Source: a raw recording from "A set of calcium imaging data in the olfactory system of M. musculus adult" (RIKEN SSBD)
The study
The authors use in vivo two-photon GCaMP imaging in adult mice to compare activity during nasal airflow and during odors at several dilutions, in sensory neurons, their axon terminals in glomeruli, and mitral/tufted cells.

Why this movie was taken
It is one trial of a concentration series that also has a blank, guaiacol 1:100 and weaker acetophenone. The mouse is tracheotomized and artificially sniffed, one cycle per 0.6 s (inferred). GCaMP3 reports calcium in olfactory bulb mitral/tufted cells (dendrites in glomeruli, inferred). Odor: acetophenone 1:100 (inferred from the file label). Stimulus times are not recorded; onset at about 55 s is inferred from signal timing in sampled trials of the series, and offset is unknown. Both panels show the same 453 x 24 µm strip (0.66 µm per pixel, enlarged 3x). Top: fluorescence, lightly smoothed. Bottom: dF/F against the mean of 48-53 s, 4 µm blur, offset not subtracted: black no change, red +30%, yellow +80%, white +150% or more, blue -25%, cyan -50%. 214 frames, 0.103 s apart, each the mean of 3 scans, from 48.0 to 69.9 s of a 73 s recording. No motion or bleaching correction; no breathing trace.

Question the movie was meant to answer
Does calcium signal along the strip change during the trial, and if so where, when and in which direction?

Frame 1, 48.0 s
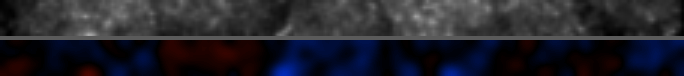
The strip probably crosses a row of olfactory bulb glomeruli, where the apical dendritic tufts of mitral and tufted cells receive glutamate from sensory axons. In mice, each glomerulus collects axons expressing one receptor type, so tufts within it tend to respond together, while periglomerular and short-axon cells inhibit them within and between glomeruli. Depolarization and spikes that spread back into the tuft admit calcium, which GCaMP3 reports with a lag of a few hundred milliseconds. Airflow alone can also drive the tufts, because many sensory neurons are mechanosensitive. The trial asks which tufts acetophenone excites or suppresses beyond this airflow-driven background.

For now the tufts are in their baseline state, about 7 s before the inferred odor onset. Resting GCaMP3 fluorescence shows mottled neuropil divided by darker gaps into patches of roughly 60–90 µm, a plausible glomerular size. Calcium is uneven but near its baseline mean: one whole patch sits slightly above it and the next slightly below. Because these offsets roughly follow patch borders, they may reflect tufts at different phases of the artificial sniff or ongoing network activity, though one frame cannot separate that from noise. The small, stronger spots at the strip's edge may come from tissue motion.

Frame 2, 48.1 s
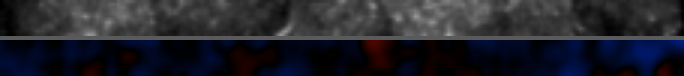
The tufts are still in their pre-odor baseline, with no sustained calcium rise or fall. The patch that sat about 3% above its mean has dropped just below it within 0.1 s, while its neighbour, which sat about 5% below, has come back to its mean. Each value averages a whole patch, where frame-to-frame noise is only about 1%, so these opposite changes are probably real activity. They keep alive the idea that glomeruli sit at different phases of the sniff, although two frames cannot show a rhythm.

A drop this small and fast is possible for GCaMP3, whose decay time constant is about 150 ms from high calcium (PMC4429559). Movement explains it poorly, because the bright process at the border between these two patches keeps its place and only brightens.

A new small rise, about 15–20 µm across, lies near another patch border, and the last patch is slightly below its mean. Neither counts as a response unless it persists or recurs with the 0.6 s sniff.

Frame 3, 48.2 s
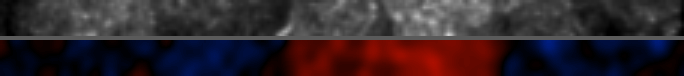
Tufts in two adjacent mid-strip patches take on calcium together before the inferred odor onset, most simply because a volley of excitation reached both at once. Within 0.1 s the first goes from its mean to about 10% above it and the second to about 15%, with local values near 20%. The rise fills about 135 µm and stops sharply at the outer patch borders, one marked by the bright process. Tissue movement or noise would not readily lift whole patches within such borders, so this looks like the first real transient, though its persistence is untested. It is fast but within reach of GCaMP3's rise.

Airflow-driven sensory input is a likely trigger, and a spontaneous network burst is the alternative; recurrence every 0.6 s would favor airflow. The patches are probably two glomeruli, since a darker gap still separates them.

Flanking tufts remain slightly below their mean. That need not be inhibition, because a reference averaged over several seconds of transients lies above the resting level.

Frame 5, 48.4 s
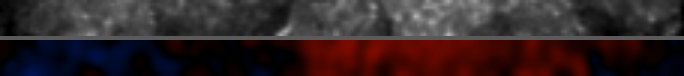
The calcium transient in the two mid-strip tuft patches is brief, and a third patch now follows it. The pair stays elevated for about 0.2 s, peaking at 48.3 s near 15% in the first patch and 20% in the second, then easing to about 11% in both. The input volley has probably ended and calcium has begun to clear, a pace GCaMP3 can follow in a mouse glomerulus, since its decay time constant is about 150 ms from high calcium (PMC4429559).

Meanwhile the tufts next to the second patch go from about 3% below their mean to about 8% above it, filling about 50 µm and ending near their far border. Their low start was therefore probably a trough before their own transient, not inhibition. A lag of about 0.1 s between glomeruli fits receptor-specific latencies within a sniff, as known from other mouse work; lateral spread from the earlier pair is less likely but not excluded. Tufts on the other flank only return from their low to about their mean, so the activity is selective.

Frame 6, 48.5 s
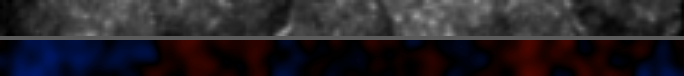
The brief pre-odor rise is over in the two mid-strip tuft patches, which go from about 11% above their mean to about zero within 0.1 s. The third patch, which rose last, keeps about 5%, so the order of return matches the order of onset.

That fall is quick but plausible, since the signal is small and GCaMP3's decay time constant is about 150 ms from high calcium (PMC4429559). A slight shift in focal depth could also dim whole patches, but it should not leave a neighbour rising. Sideways drift explains it poorly, since a bright spot in the neuropil dims in place. Recurrence near 48.8 s would support sniff-driven input, though tissue movement locked to the sniff or to breathing could recur too.

Tufts on the other flank of the bright process climb from about 5% below their mean at 48.2 s to about 3% above it. The climb is small but larger than patch-wide noise, and it starts as the pair falls, so this glomerulus is probably driven later in the cycle. The patch beyond stays slightly below its mean, which could be a trough between its own transients rather than inhibition.

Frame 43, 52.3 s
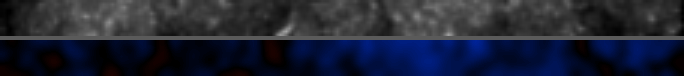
The tufts are still in their pre-odor state, cycling between small calcium rises and troughs with no sustained shift. The mid-strip pair climbs to roughly 10–15% above its mean at 51.9 s, returns to baseline by 52.1 s and reaches about 10% below it at 52.2 s. The third patch again peaks slightly later, and the patch across the bright process again rises only as the pair falls. This order matches the one near 48.2–48.5 s, and the rises between them repeat every 0.60 s, so sniff-driven input arriving at a different phase in each glomerulus is now the best explanation. Averaged over the baseline, the third patch lags the pair by about 0.1 s and the patch across the bright process by about 0.2 s.

Neighbours change in opposite directions up to a sharp border while the bright process stays in place, and the strip shows no measurable sideways shift with the sniff. Sniff-locked focal shifts are not excluded but would have to differ between neighbouring glomeruli. The present lows are probably troughs between inputs, with no need for inhibition.

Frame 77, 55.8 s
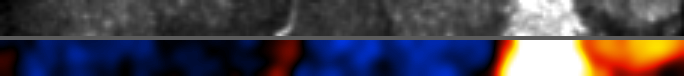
Acetophenone has probably now reached the nose, and tufts in two neighbouring glomeruli respond strongly, as expected if their sensory axons carry receptors it activates. The third patch climbs from about 30% above its mean at 55.3 s to about 100% one frame later, and stays near or above 150%, the top of the scale, from 55.5 s. The core of the last patch reaches roughly 60–70% and levels off. Neither falls back within this sniff, unlike the brief baseline rises, so calcium entry is outpacing clearance; the steep edges and steady texture rule out movement as the main cause. The bright process also starts to take on calcium, about 15%, while both its neighbours sit below their means, so it belongs to a separately driven structure.

The second of the mid-strip pair rises about 17%, roughly 0.1 s earlier than its sniff rhythm predicts, and by 55.8 s has sunk to 12% below its mean. Its partner misses its expected peak and stays about 10% low. Tufts of the first patch also miss theirs, and those just beyond the bright process stop cycling. These lost peaks are the first hint of suppression, through periglomerular or short-axon inhibition or weaker sensory input, but one sniff cannot establish it.

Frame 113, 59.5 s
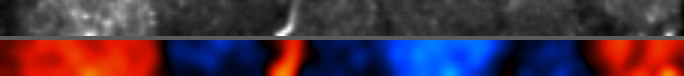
Over these four seconds the odor activity has redistributed across glomeruli. Tufts of the third patch stay near the top of the scale only until about 56.5 s, fall by half within 0.3 s and cross below their mean by 58.1 s. Tufts of the last patch decline more slowly, from a core near 75% to roughly 25%. The first patch, which was below its mean, steps up sniff by sniff from 56.0 s and peaks at about 67% near 58.1 s; it now swings between about 32% and 53%. It starts while the other two are still strong, so it is a delayed response rather than a post-odor rebound. The bright process climbs to about 45–50% by 56.7 s and holds there with a sniff ripple. With these two still driven, odor has probably not ended, and adaptation of sensory input, depolarization block or inhibition could explain the third patch's collapse.

The second of the mid-strip pair is about 25% low by 56.4 s and 28% now, without a sniff peak. Inhibition or reduced sensory drive could explain this; in other mouse work, suppressed mitral/tufted calcium almost always came with suppressed glutamate input (PMC8059884). Its partner stayed low until about 57.8 s and now makes small peaks. Tufts just beyond the bright process are only 5–7% low, yet their sniff cycle has almost vanished. A focal shift explains these separate time courses poorly.

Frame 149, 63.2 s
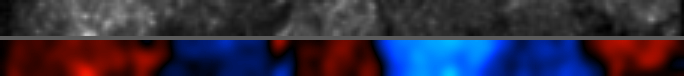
The tufts switch together to a new state at about 61.4–62.2 s, as expected if the odor stops then, although its timing is not recorded. Tufts of the first of the mid-strip pair jump from peaks of about 11% to 27–30%, so their sniff cycle becomes larger than before odor. Tufts of the first patch, still peaking near 45% at 61.6 s, drop to roughly 6–20%. The bright process loses its 45–50% plateau within about 0.8 s and now lies slightly below its baseline. Texture stays in place across the strip, so this is most simply calcium clearing, with a small focal change not excluded.

Tufts of the last patch reach their mean at 61.5–62.3 s and then resume sniff peaks of about 25%. These follow the first of the pair by some 0.2 s; before odor the lag was under 0.1 s.

Suppression also outlasts the switch. The second of the pair is about a third below its mean without a sniff peak, too long for a trough between inputs. Lasting inhibition or reduced sensory drive fits better. The third patch, once the strongest responder, is about 13% low and no longer cycles, perhaps an after-suppression. Tufts just beyond the bright process remain slightly low and almost still.

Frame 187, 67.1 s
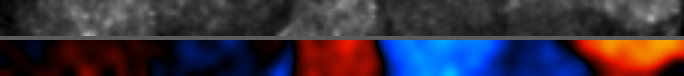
Tufts of the last patch have regained a strong calcium response about 12 s after inferred odor onset, so their weakening by 62 s was not a steady decline. Their sniff peaks grew over about 3 s and have levelled off: the core now swings between roughly 25% and 63% above its mean. Within a sniff calcium falls over about 0.3 s and rises again over 0.2–0.3 s without fully resetting, as expected when GCaMP3 follows repeated sensory volleys. Recovery from adaptation, released inhibition or residual odor could explain the return; odor timing is unknown.

The first of the mid-strip pair still cycles, from about 5% to 26%, again peaking before the last patch. Its partner stays about a third low without a sniff peak, so suppression is stable and specific to that glomerulus. Continued cycling next door argues against general loss of airflow drive or bleaching. The third patch remains about 10–13% low and still. Tufts just beyond the bright process are regaining a small sniff cycle that had nearly vanished. The first patch has returned to a baseline-sized cycle near its mean, its delayed drive apparently spent.

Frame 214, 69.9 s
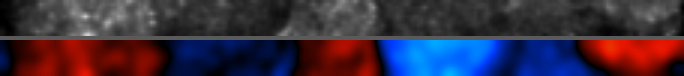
The glomeruli end the movie with separate sniff rhythms on top of a lasting, glomerulus-specific shift in calcium. The core of the last patch climbs from about 20% above its mean to 57% in 0.2 s, then falls to about 28% over the next 0.3 s, fitting one broad volley per sniff followed by clearance.

Tufts in the first patch and the first of the mid-strip pair do the opposite, sinking to near zero as the last patch peaks and then recovering to about 15%. The first patch's cycle is now about as large as before odor, so it is probably the ordinary airflow drive and not the delayed odor response. Sensory volleys arriving at different phases probably cause this opposition. The last patch now follows the pair by about 0.2 s, against less than 0.1 s before odor, so its timing within the sniff has changed as well as its size. Tufts just beyond the bright process have regained most of their sniff cycle.

The pair's second member stays about a third low without cycling, and the third patch about 10–13% low. Suppression thus outlasts strong excitation, through inhibition or weakened sensory input that calcium alone cannot distinguish. A focal shift alone should not abolish the rhythm in these two while neighbours keep theirs.

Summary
Each glomerulus gathers sensory axons of one receptor type onto mitral/tufted dendrites, while local interneurons inhibit within and between glomeruli. From 48.0 to about 55.2 s, the patches, probably separate glomeruli, cycled by about 5–15% every 0.60 s. Their order repeated: the third patch lagged the mid-strip pair by about 0.1 s and the patch across the bright process by 0.2 s. This fits airflow-driven input at different sniff phases.

At about 55.3 s, probably as acetophenone arrived, tufts of the third patch rose to 150% or more and the core of the last patch to about 75%. The bright process joined at 55.4–56.7 s, reaching 45–50%. The first patch followed from 56.0 s and peaked near 67% at 58.1 s. The third collapsed below baseline by 58.1 s, and the last declined to its mean by about 61.5 s. The second of the pair fell 25% within a second and ended about a third low. The patch across the bright process and, after its collapse, the third patch also lost their sniff cycles; the former largely regained its cycle by the end.

At 61.4–62.2 s, probably odor offset, the first patch and bright process dropped while the first of the pair began larger cycles. The last patch then built up a strong rhythm that lasted to the end.

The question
Yes, calcium changes along the strip, in both directions and glomerulus by glomerulus. Rises begin in the third and last patches at 55.3 s, in the bright process at 55.4 s and in the first patch at 56.0 s. A lasting fall begins in the second of the pair at about 55.6 s. A second coordinated change comes at 61.4–62.2 s.

The movie answers where, when and in which direction clearly. The blank trial supports odor as the cause of most of it: its glomeruli keep small, steady cycles with unchanged phases, and none shows a comparable loss of rhythm. The exception is the second of the pair, which rises by about 50% at the same time in the blank, so a flow change, vehicle or contaminant also drives it. Its lasting fall is absent there but appears in the weaker acetophenone and guaiacol trials. The loss of cycling in suppressed glomeruli beside cycling neighbours argues against focal drift as the main cause. Stimulus times remain inferred, and this is one trial at this concentration.

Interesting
First, the last patch declines during odor, then shows much larger sniff-locked swings after about 63 s. At both weaker acetophenone dilutions it stays active until about 61.5 s and then falls below baseline, so this late rise is peculiar to the strong odor here. Recovery from adaptation, released inhibition or residual odor could explain it. I am confident of the change but not the cause; repeats with recorded odor concentration and airflow would separate these.

Second, the second of the pair loses its sniff peaks for over 13 s while its neighbour keeps cycling. Lasting inhibition or silenced sensory input could explain this. In other mouse work, suppressed mitral/tufted calcium was nearly always matched by less glutamate input (PMC8059884), which favors the second. I am confident of the loss. Imaging axon terminals and glutamate in the same glomerulus, with GABA receptors blocked, would test it.

Third, timing changes as well as amplitude: the last patch lagged the pair by under 0.1 s before odor but by about 0.2 s after 62 s, while the blank shows no such shift. Slower sensory input or inhibition early in the sniff could delay it. I am fairly confident of the shift, less so of its cause. Recording the breathing trace, varying sniff rate and imaging a calcium-insensitive dye would help decide.

